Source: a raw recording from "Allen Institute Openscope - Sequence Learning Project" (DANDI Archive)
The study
Head-fixed mice on a running wheel passively watch three 2 s natural movie clips (A, B, C) while two-photon microscopy images four visual cortical areas at two depths each. Random-order sessions come before and after training sessions with a fixed A-B-C sequence. The collection was made to ask whether cortical neurons come to predict a learned sequence, and whether this is common to several areas.

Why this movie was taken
It is an unselected excerpt of a training session, repeats 332-342 of 500, 33 min in, after 4 earlier training sessions. Awake female mouse 703102, 143 days old, Cux2-CreERT2;Camk2a-tTA;Ai93: GCaMP6f in upper-layer excitatory neurons, brighter when a cell fires. Lateromedial visual cortex (LM), one plane 279 µm deep. Left: fluorescence, fixed contrast. Right: same field as dF/F against each pixel's median in this clip, black 0% to white +29%, smoothed more; flickering speckle is noise. 142 frames, 0-59.32 s, about 0.42 s each (4 raw frames averaged, so fast events blur); 1.2 µm per pixel. Motion-corrected by the authors; no bleaching correction stated. Clips run back to back: C at 0.8 s, A 2.8, B 4.8, then every 2 s in the same order. Running speed 0 throughout.

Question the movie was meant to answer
Does fluorescence in this LM field change during the fixed sequence, where and when, and is any change related to particular clips?

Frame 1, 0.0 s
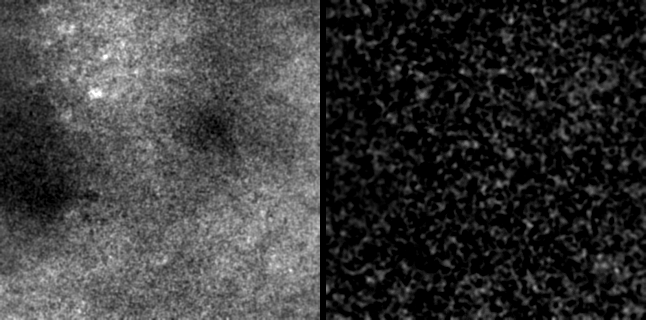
The excitatory network in this patch of LM, a higher visual area receiving strong input from primary visual cortex, shows no clearly active cell as the movie opens, while clip B is in its last 0.8 s. Cux2-lineage pyramidal cells carry GCaMP6f; when they spike, voltage-gated channels admit calcium, the indicator binds it and brightens, then dims over several hundred milliseconds as calcium is pumped out. At 279 µm the plane probably lies in deep layer 2/3 or near layer 4.

Here the label is mostly a diffuse haze, probably neuropil: dendrites and axons of many cells too fine to resolve, plus out-of-focus light. A few compact bright spots stand out in the upper left part of the field and could be small somata, or dendrites cut across, but no clear ring-shaped cell bodies are visible. The two dark zones are probably shadows of overlying blood vessels, where weak firing would be hard to detect.

The dF/F map shows scattered speckle with no convincing single cell, but the diffuse signal sits about 1% above its usual level. Weak activity shared by many fine processes is therefore possible, though one frame cannot show a response to B. Through the coming A-B-C repeats, the mouse stays still, so locomotion cannot drive changes. Activity recurring at the same clip would suggest visual drive; prediction itself would need comparison with random-order sessions.

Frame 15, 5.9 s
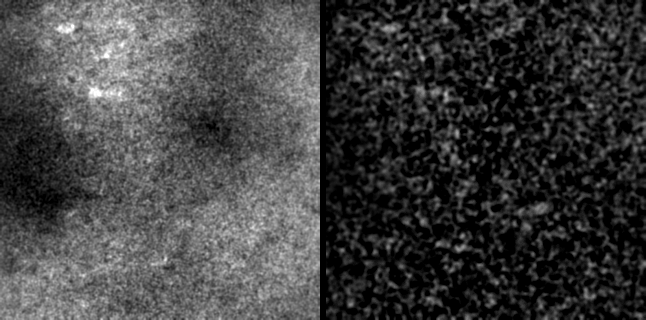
A few neurons fire in close succession during clip A, and the neuropil then brightens across LM during clip B. Clip C passes without a clear local response. At 3.4 s, 0.6 s into A, a central site and one below the right-hand vessel shadow are already active, while an upper-left site is only starting. At 3.8 s the upper-left site is far beyond the top of the dF/F scale and the central one is fading; by 5.0 s all three are near baseline. These staggered rises and decays fit GCaMP6f reporting brief bursts of spikes.

The strongest site is probably a soma, with a faint tail that may be a dendrite; the smaller two could be somata or dendrites. Their firing within about 0.5 s of one another may reflect shared visual input from primary visual cortex, but one trial cannot separate this from spontaneous activity.

At 5.0 s, 0.2 s into B, a small lower-right site brightens briefly. Diffuse dF/F then climbs by 2-3% over the whole field at 5.5-5.9 s, with no single cell dominating beyond a modest rise at the brightest resting spot. Many weakly driven axons and dendrites could produce this, so B may evoke a shared response; repeats must test it.

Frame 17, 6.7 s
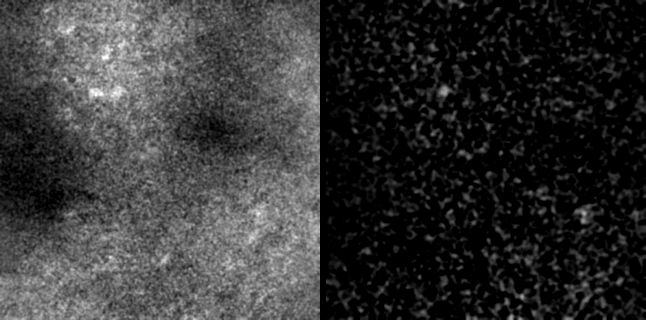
The shared neuropil signal stays high until 6.3 s and then collapses as clip B ends, while one or two individual sites brighten on top of it. Diffuse dF/F drops by nearly 3% between 6.3 and 6.7 s across the field. Many fine processes losing a common drive, and clearing their calcium together, would produce that; less stray light from the clip could too.

A compact site beside the brightest resting spot in the upper part of the field starts to brighten at 5.9 s, is clear in both fluorescence and dF/F at 6.3 s and remains visible at 6.7 s, consistent with GCaMP6f after a small number of spikes. By then a second, weaker patch has appeared in the lower right. It is roughly soma-sized but irregular, so it could be a slightly out-of-focus cell body or dendrites, and one frame makes it tentative. It also falls so close to the switch to C that it cannot be assigned to either clip. Repeats must show whether any of this is visually driven.

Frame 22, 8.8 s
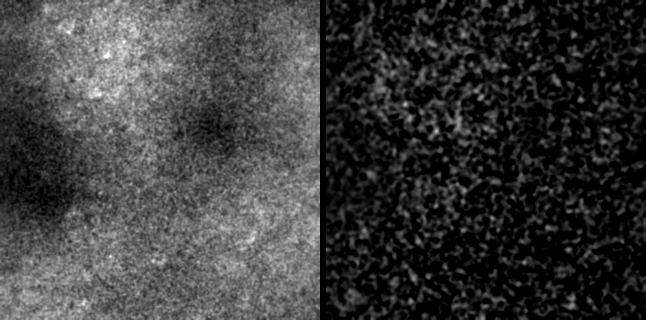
Clip C plays through without recruiting any clear group of LM neurons; activity is sparse, weak and brief. Both sites active late in B are back near baseline by 7.2 s, as expected once calcium is cleared. The upper one brightens faintly again at 8.0 s, perhaps from a few more spikes. Neighbouring resting spots also change shape from frame to frame, so slight axial brain movement could contribute to this flicker, and perhaps to the earlier rise there.

At 8.4 s a thin oblique process lights up at the upper right edge in both fluorescence and dF/F, then is gone by 8.8 s. It is probably a dendrite or axon carrying a short calcium signal, or one moving briefly through the plane.

The neuropil is weakly raised in the lower right at 8.0 s, then around the upper left at 8.8 s. That could be shifting local input or movement. A is only just starting at 8.8 s, so this last rise cannot yet be called a response to it.

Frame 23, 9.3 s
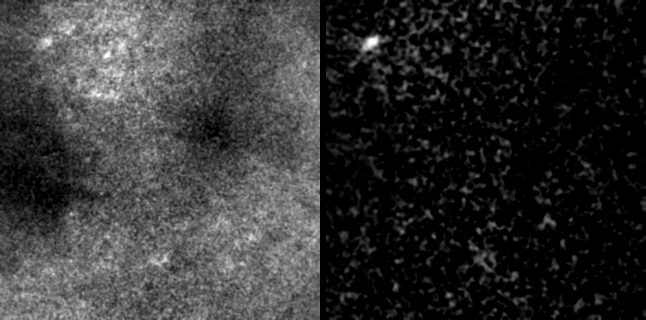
One neuron in the upper left of the field fires strongly about half a second into clip A, while the surrounding LM network stays quiet. Between 8.8 and 9.3 s a compact site there goes from baseline to the top of the dF/F scale, and a matching spot appears in the fluorescence. This fast rise fits GCaMP6f binding calcium after a burst of spikes. The site is about soma-sized and slightly elongated, so it is probably a cell body, perhaps with the base of a dendrite. Nearby resting spots change shape only slightly, so axial movement alone is an unlikely cause.

The diffuse neuropil rise around the upper left at 8.8 s has subsided, so it was not the start of a sustained population response to A. Two faint patches in the lower half are too weak to call.

Strong firing has now occurred in two successive A clips, but in different cells. The soma that fired most strongly in the previous A lies about 30 µm from this one and stays near its resting level, so neither cell has yet shown a repeatable response to A.

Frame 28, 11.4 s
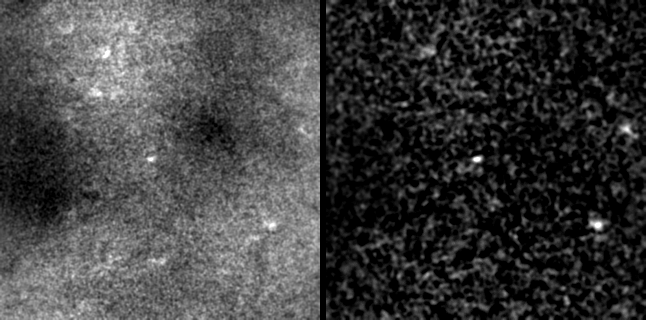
As clip A gives way to B, activity in LM passes from one strong cell to a different set of scattered sites, and the neuropil brightens again. The upper-left cell peaks near 40% at 9.7 s and is almost at baseline by 10.1 s, a half-time of roughly 0.2 s that is quick but plausible for GCaMP6f after a short burst. The site below the right-hand vessel shadow, active in the previous A, brightens weakly at 9.7 s, again about 0.9 s into the clip.

The rest of A is quiet. At 10.9 s, as B begins, a small central site and a lower-right one start to brighten; by 11.4 s both are strong and a third has joined near the right edge. They are probably small somata or dendrites cut across. The lower-right site also fired 0.2 s into the previous B, so its return at the same phase is the first hint of a cell or process driven by B's onset.

The diffuse signal rises by about 2% over the same second, as it did in the previous B. Shared visual input to many fine processes would explain both rises, though two repeats are few and stray light from the clip could do the same.

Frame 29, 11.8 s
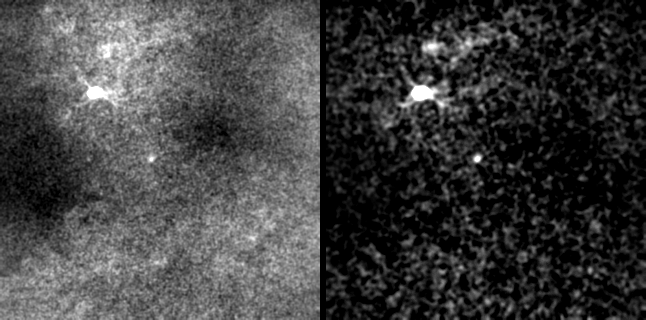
One upper-left pyramidal cell fires a strong burst about 1 s into clip B. Its soma, barely above background at 11.4 s, now exceeds the top of the dF/F scale, and several dendrites brighten with it. The calcium probably enters the soma and proximal dendrites together as action potentials spread back into them. This cell coincides with one of the compact resting spots, so that spot was at least partly a soma. Movement alone is unlikely to reveal such a bright branching cell.

The central site stays active. The lower-right and right-edge sites are already back near baseline, as expected after brief firing. A patch and an oblique streak above the firing cell brighten modestly, perhaps dendrites of another neuron, while the raised diffuse signal persists, dimming slightly only in the lower right.

The same soma brightened modestly at 5.5-5.9 s, at a similar phase of the previous B, but far less and without visible dendrites. Input during B may therefore favour this cell, though such unequal responses do not yet make it reliable.

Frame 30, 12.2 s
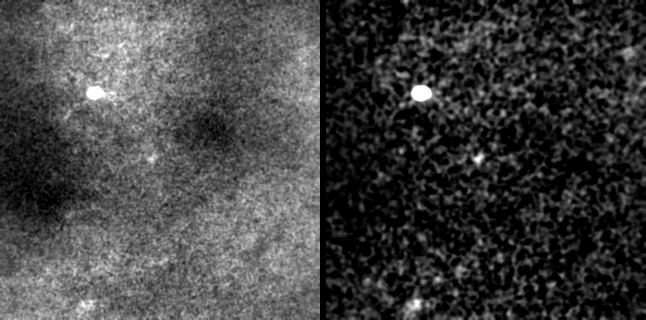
The upper-left pyramidal cell still holds high calcium in its soma about 1.4 s into B, while the signal in its dendrites has largely faded. The soma stays above the top of the dF/F scale, so continued firing cannot be told from slow decay after the burst. Thin dendrites have more membrane for their volume and generally clear calcium faster than a soma, which probably contributes here. A slight axial shift could also take fine branches out of the plane while sparing the thicker soma. The patch and streak above the cell vanish over the same 0.4 s, and the resting spots there change shape, so movement is a real possibility.

The central site holds nearly steady, so it has probably kept firing for over a second. A new, irregular patch brightens near the lower-left edge in both fluorescence and dF/F, perhaps a slightly out-of-focus soma or clustered dendrites.

Diffuse dF/F meanwhile stays nearly 3% above its usual level, for the second B in a row. Individual sites thus fire at staggered times on top of a shared neuropil rise, which could reflect common visual input.

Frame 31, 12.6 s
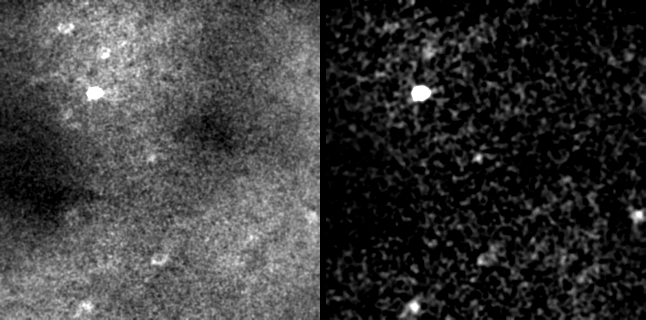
The upper-left pyramidal cell keeps its high calcium into the last 0.2 s of clip B, while the shared neuropil signal falls away. Its soma remains above the top of the dF/F scale, so continued spiking and slow clearance still cannot be separated. The central site begins to fade, as expected once firing stops, whereas the lower-left patch strengthens and becomes more compact, making a soma more likely. A site at the right edge brightens strongly, and a faint crescent appears in the lower middle; neither can yet be linked to B.

Two resting spots above the firing cell reappear as small rings with little dF/F change. They are probably somata with GCaMP6f excluded from the nucleus, so the opening doubt about ring-shaped cells can be relaxed. Their return, along with sharpening of other fixed spots, suggests the plane shifted slightly away and came back. The bursting cell's dendrites do not return with them, which favours real calcium clearance there.

Diffuse dF/F drops from nearly 3% to about 1%. B thus ends as the previous B did, with a field-wide fall that fits many processes losing common input, although stray light could change too.

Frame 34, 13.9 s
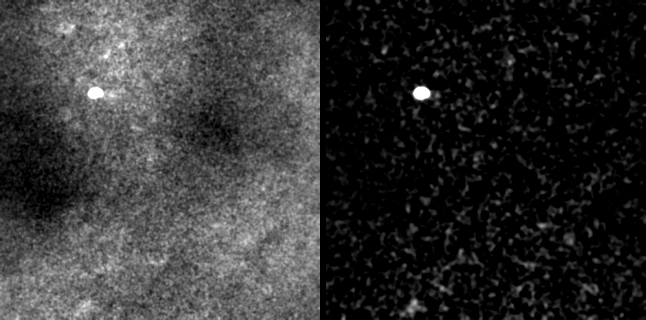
The upper-left pyramidal cell carries its high calcium across the switch from B into clip C, so its activity is not confined to one clip. Its soma is still above the top of the dF/F scale about 1.1 s into C, roughly 2 s after the burst appeared. GCaMP6f usually decays within several hundred milliseconds, so further spiking after 11.8 s is likely, although a very large initial burst could also stay off scale this long. The bright soma area shrinks slightly by 13.9 s and only a faint stub of dendrite remains beside it, perhaps because calcium is starting to fall.

Elsewhere the network quietens. The central, lower-middle and right-edge sites fade soon after C begins, while the lower-left patch weakens but persists. At 13.0 s a resting soma in the upper left and its surrounding neuropil brighten modestly, then return to baseline by 13.5 s. That could be a brief input at C's onset, but changing spot shapes keep axial movement possible. C again recruits no sustained group of cells.

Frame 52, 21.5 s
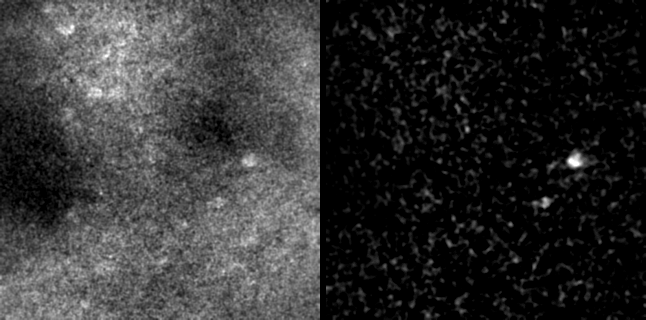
Activity in LM passes from the upper-left pyramidal cell to a different cell beside the right-hand vessel shadow, while two smaller sites repeat their earlier timing. The upper-left soma stays at or near the top of the dF/F scale until 14.7 s, almost 3 s after its burst, which probably required repeated spiking. It falls by about half at 15.1 s, just into A, partly recovers through 16.4 s, and is near its resting level by 17.2 s.

The cell beside the shadow appears faintly at 18.9 s, as C begins, is off scale by 19.8 s and stays bright through 21.5 s, 0.7 s into A. Its rounded signal suggests a soma kept active by repeated spikes across both clips.

The smaller site below that shadow fires at 15.6 s and again at 21.5 s, each time 0.7-0.8 s into A. It has now been detected at this phase in every A, which makes it the best candidate so far for a cell or process driven by that clip. The lower-right site fires at 17.2 s, 0.4 s into B, its third B onset in a row. The neuropil is only weakly raised in this B, then sinks below its usual level in C and during A.

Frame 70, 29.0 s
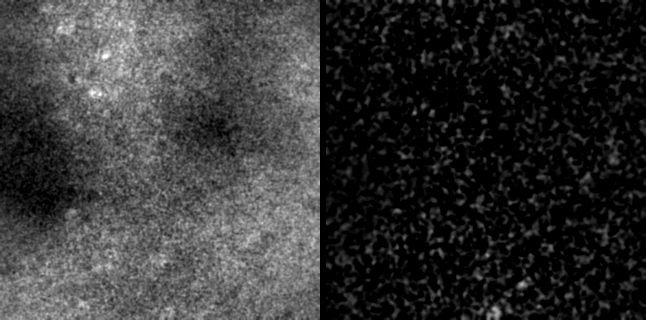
The cell beside the right-hand vessel shadow finishes a burst lasting about 4 s and clears its calcium, leaving LM mostly quiet. Its soma peaks at 21.9 s, holds near the top of the dF/F scale to 22.7 s at the very end of A, then declines through B and has no clear signal by 25.2 s. Such a plateau probably took repeated spiking. The smaller site below the shadow, about 60 µm away, is quiet by 22.3 s, so the two did not fire as a lasting pair. In the next A the shadow cell stays silent, which argues against a reliable response to A, while the smaller site gives only a doubtful rise at 27.3 s.

Diffuse dF/F rises across the field at 23.6-24.0 s in B and has subsided by 24.4 s. It rises briefly as A opens at 26.9 s, mainly in the upper left, then drops to about 2% below its usual level at 27.3 s. This repeats a pattern of rises in B and low levels in A, suggesting that the clips set the neuropil's level.

The upper-left pyramidal soma brightens modestly at 26.9 and 27.8 s. A weak lower-edge site starts late in A, at 28.6 s, and is still visible 0.2 s into B.

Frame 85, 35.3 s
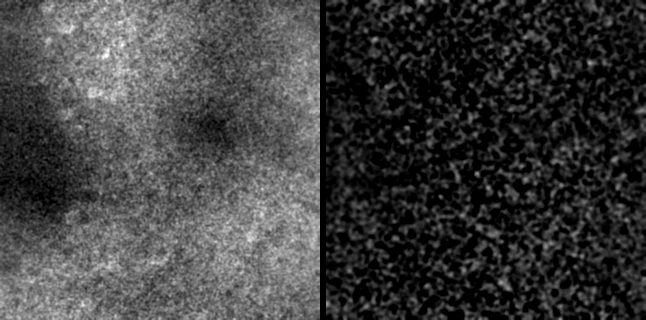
Separate sites fire briefly in turn while the neuropil again rises and falls with clip B. Diffuse dF/F is 1-2% up from 29.4 to 30.3 s and back down by 30.7 s. The upper-left soma that fired in the first A brightens modestly at 29.9 s. A top-edge site fires strongly around the switch from B to C, at 30.7 s, and fades by 32.0 s. Then an elongated site, perhaps a dendrite or small soma, fires in the lower half, with a fainter oblique process nearby.

A broad, dim patch above the right-hand vessel shadow is active at 32.0 s in C and again at 34.5 s in A. It lies about 100 µm from the earlier shadow cell, so it is a different structure, perhaps an out-of-focus soma or clustered dendrites. A site beside the left shadow rises at 33.2 s, peaks at 33.7 s and is gone by 34.5 s, which fits a short burst in A. The small site below the right-hand shadow also brightens weakly at 33.7 s, once more about 0.9 s into A.

Between 34.9 and 35.3 s, just after B begins, diffuse dF/F jumps by about 4% across the field. Some rise has accompanied each B so far, so neuropil drive by this clip is becoming more convincing.

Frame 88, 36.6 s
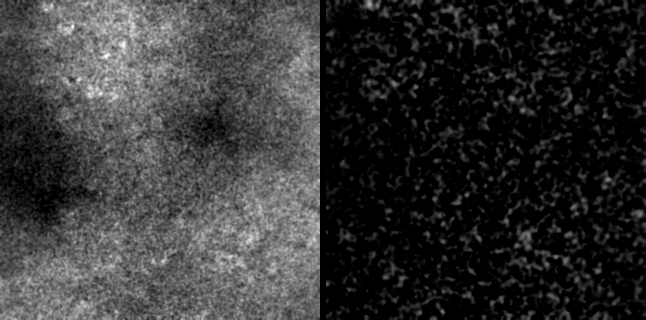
The top-edge cell or process in the upper left fires again during clip B, while the neuropil stays raised and then falls back. The site brightens about 1 s into B, peaks near 36.2 s and is fading at 36.6 s. It shows in both fluorescence and dF/F, which fits GCaMP6f after brief spiking. It occupies the same position as the site that fired around the previous B-to-C switch, so it is probably the same cell, active late in two successive B clips. Lying at the border, it could also be partly revealed by a small shift.

The diffuse rise holds at about 2.4% from 35.3 to 36.2 s and drops below its usual level at 36.6 s, 0.2 s before C. Each earlier B ended with such a fall, so the change follows the clip rather than occurring at random. Shared visual input to many axons and dendrites, with their calcium clearing as the drive ends, is the most natural biological reading. Resting somata change shape a little from frame to frame, but not together with the diffuse signal, so axial movement is a weak explanation; stray light remains possible.

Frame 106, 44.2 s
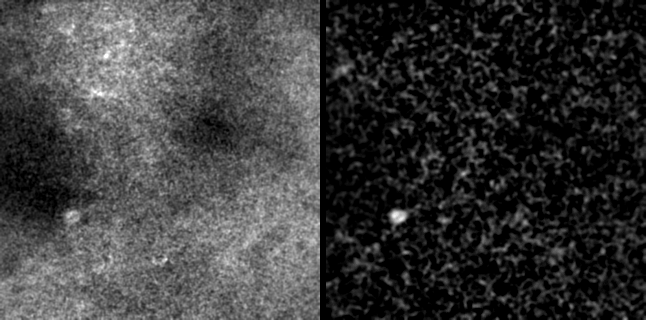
Separate neurons fire for a second or so in different clips, while the neuropil sinks in A and rises again in B. The top-edge site flares once more at 37.4 s, in C. The upper-left pyramidal cell that burst in an earlier B starts to brighten at 38.7 s, around the switch from C to A, stays high until 40.0 s and is near baseline by 40.4 s. That is longer than a single brief GCaMP6f transient, so it probably spiked repeatedly. Its firing still has no fixed clip.

A bottom-edge site close to the one active at 28.6 s fires strongly at 40.0 s, again in the second half of A, and fades over the next second. Two occurrences do not make it a reliable response.

Diffuse dF/F is modestly raised through much of C, falls to about 2% below its usual level in A, then climbs at 41.2-42.1 s in B and collapses by 42.5 s. The rise in C shows that neuropil activity is not unique to B.

At 44.2 s, 1.4 s into C, a cell at the lower tip of the left vessel shadow lights up. Its bright ring is probably cytoplasmic indicator around a nucleus, and its absence one frame earlier, with strong dF/F now, favours sudden spiking.

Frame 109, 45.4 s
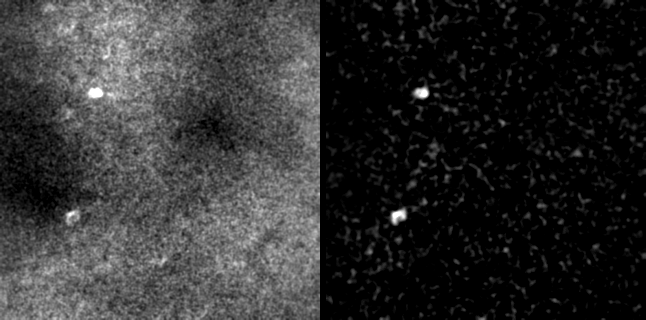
An upper-left neuron fires a strong burst around the switch from clip C to A, while the cell at the left shadow's tip stays active. The upper-left site, the pyramidal soma that burst earlier, starts brightening at 44.6 s, is far above its resting level at 45.0 s, 0.2 s into A, and stays high at 45.4 s, which fits GCaMP6f loaded by several spikes. It also rose around the previous C-to-A switch, but 0.4 s averaging blurs its start, so a late-C response, a fast response to A, spontaneous firing and anticipation of A cannot be separated.

The shadow-tip cell drops by about half at 45.0 s and rebounds at 45.4 s as a notched ring. Other fixed spots do not dim together at 45.0 s, so two bursts separated by calcium clearance explain this better than a shift of the plane. Its signal now spans C and A.

A weaker left-edge site builds from 44.2 s, peaks at 44.6 s and fades. The diffuse signal is up by about 2% as A opens at 45.0 s, then falls below its usual level by 45.4 s, as in most earlier A clips, so the neuropil shows no lasting rise with A.

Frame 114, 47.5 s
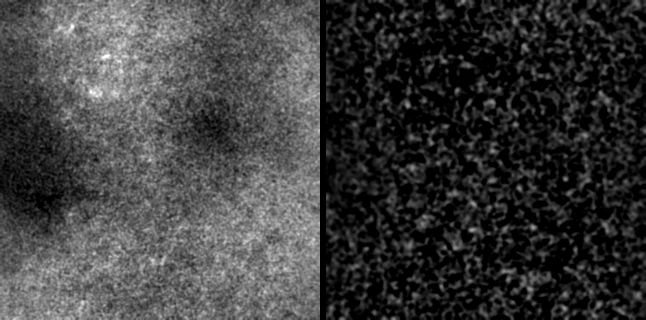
Both bursting cells clear their calcium before clip A ends, and the neuropil then brightens broadly as B starts. The upper-left cell is still strong at 45.9 s, about 1 s into A, but near its resting level by 46.3 s. The cell at the left shadow's tip falls from nearly 30% to about 5% between 45.4 and 45.9 s, leaves only a faint ring at 46.3 s, and then fades. Other fixed spots do not dim with it, so calcium clearance after the spiking stopped is the best explanation, and the speed is plausible for GCaMP6f.

Diffuse dF/F stays 1-2% below its usual level through the rest of A, then rises from 47.1 s, 0.3 s into B, and is 2% above it at 47.5 s, with no single cell standing out. Every B so far has brought some rise of this kind, so the timing is tied to the clip. Visually driven activity in many axons and dendrites is the likeliest biological cause. Stray light from the clip could mimic it, whereas axial movement is less likely because fixed structures do not change with the diffuse signal. Nothing here shows prediction.

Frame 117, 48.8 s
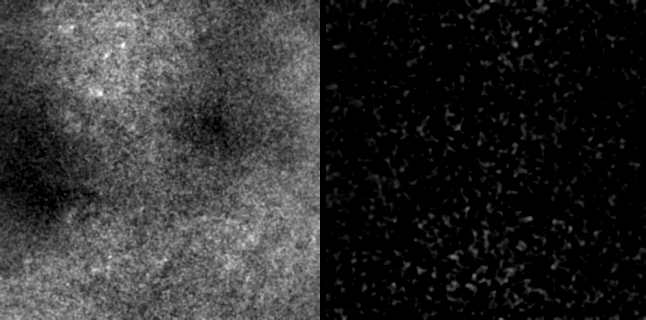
The diffuse signal that rose with clip B stays up through most of the clip, then falls across the field at the switch to C, with no clear neuron firing. Diffuse dF/F is about 2% up at 47.5 and 48.0 s, lower at 48.4 s and 2% below its usual level at 48.8 s, when only weak signal remains, chiefly in the lower half. A faint lower-left spot and a thin process at the upper right at 48.0 s last one frame, too briefly to call firing.

The fall has come at the end of every B so far, which firmly ties it to the clip's timing. Many weakly active axons and dendrites losing shared visual input could produce it as their calcium clears. But most of the drop takes about 0.4 s and spans nearly the whole field, so changing stray light from the clip fits too. Resting spots do not sharpen with the drop, which makes axial movement a weaker explanation. None of this shows prediction.

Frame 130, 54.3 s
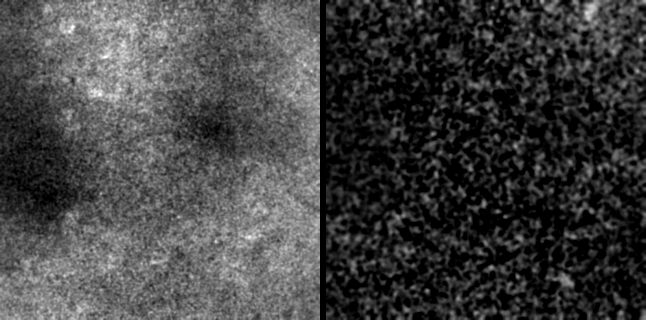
One cell or process lying within the left vessel shadow fires briefly during clip A, and the neuropil later rises again through B. The shadowed site is absent at 50.9 s, strong in both fluorescence and dF/F at 51.3 s, 0.5 s into A, weaker at 51.7 s and gone by 52.6 s, which fits a short GCaMP6f transient. A bright response can thus get through the shadow, although the dim baseline there inflates its dF/F. The small site below the right-hand shadow also brightens at 51.3-51.7 s, at the same phase of A as in earlier repeats, after missing the previous two. A right-edge site flickers at 51.7 s.

Diffuse dF/F rises slightly in early C, falls to about 2% below its usual level by 50.5 s and stays low for most of A. It blips up at 52.6 s and returns to its usual level at 53.0 s, as B starts, so that small event is separate from what follows. The B rise itself begins by 53.4 s and is strongest at 54.3 s, nearly 3% and mainly in the upper right, which keeps the link to this clip. Weak top-edge and lower-right patches at 54.3 s remain tentative.

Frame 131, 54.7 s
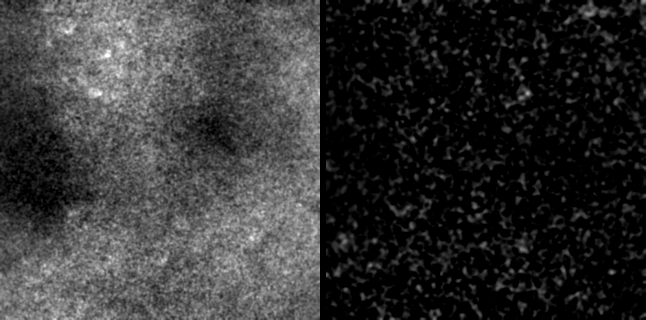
Shared neuropil signal collapses at the end of clip B, and no neuron fires strongly. Diffuse dF/F, nearly 3% above its usual level at 54.3 s, falls slightly below it across almost the whole field by 54.7 s, about 0.1 s before C. Every B so far has ended with such a drop, so it follows the clip closely. Many axons and dendrites losing common input could produce it as their calcium clears, and stray light from the clip could do so too. Fixed resting structures change little over the same interval, so axial movement is a weak explanation.

The weak top-edge patch persists in flatter form, perhaps an active process or soma, while the lower-right patch is gone and was probably no real event. A small, faint patch appears just above the right-hand vessel shadow, close to the broad patch that was active at 32.0 and 34.5 s and far from the cell that fired across C and A. It may be starting to fire, but one weak frame cannot establish that.

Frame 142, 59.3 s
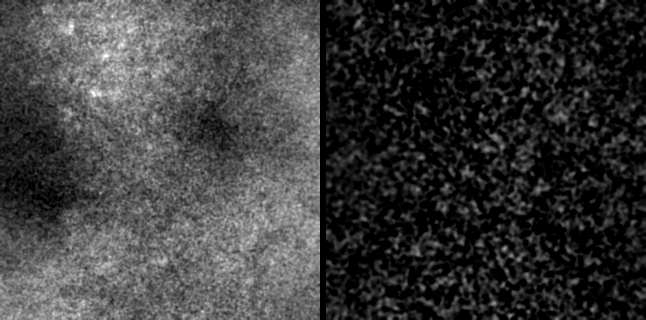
One neuron above the left vessel shadow fires a short burst in clip A, then the neuropil brightens across LM as B begins. The compact site, probably a soma, is faint at 57.2 s, strong in both fluorescence and dF/F at 57.6 s, 0.8 s into A, and nearly gone by 58.1 s, as expected for a brief GCaMP6f transient. The patches above the right-hand shadow and at the top edge are gone by 55.5 s, so neither was the start of a burst. C recruits no clear cell, and a weak central patch at 58.5 s remains tentative.

Diffuse dF/F falls to 2% below its usual level during A and is raised by nearly 2% at 59.3 s, 0.5 s into B. A has been low and B raised in every repeat, so the neuropil's level tracks the clips. Shared visual input to many fine processes could cause it, but stray light could too.

Overall, most cells fired sparsely and without a fixed clip. The exception is the small site below the right-hand shadow: it misses this A, but brightened 0.5-1 s into seven of the ten A clips, three times faintly, and in no B or C. That fits a cell or dendrite driven by a feature of A. This excerpt cannot show prediction.

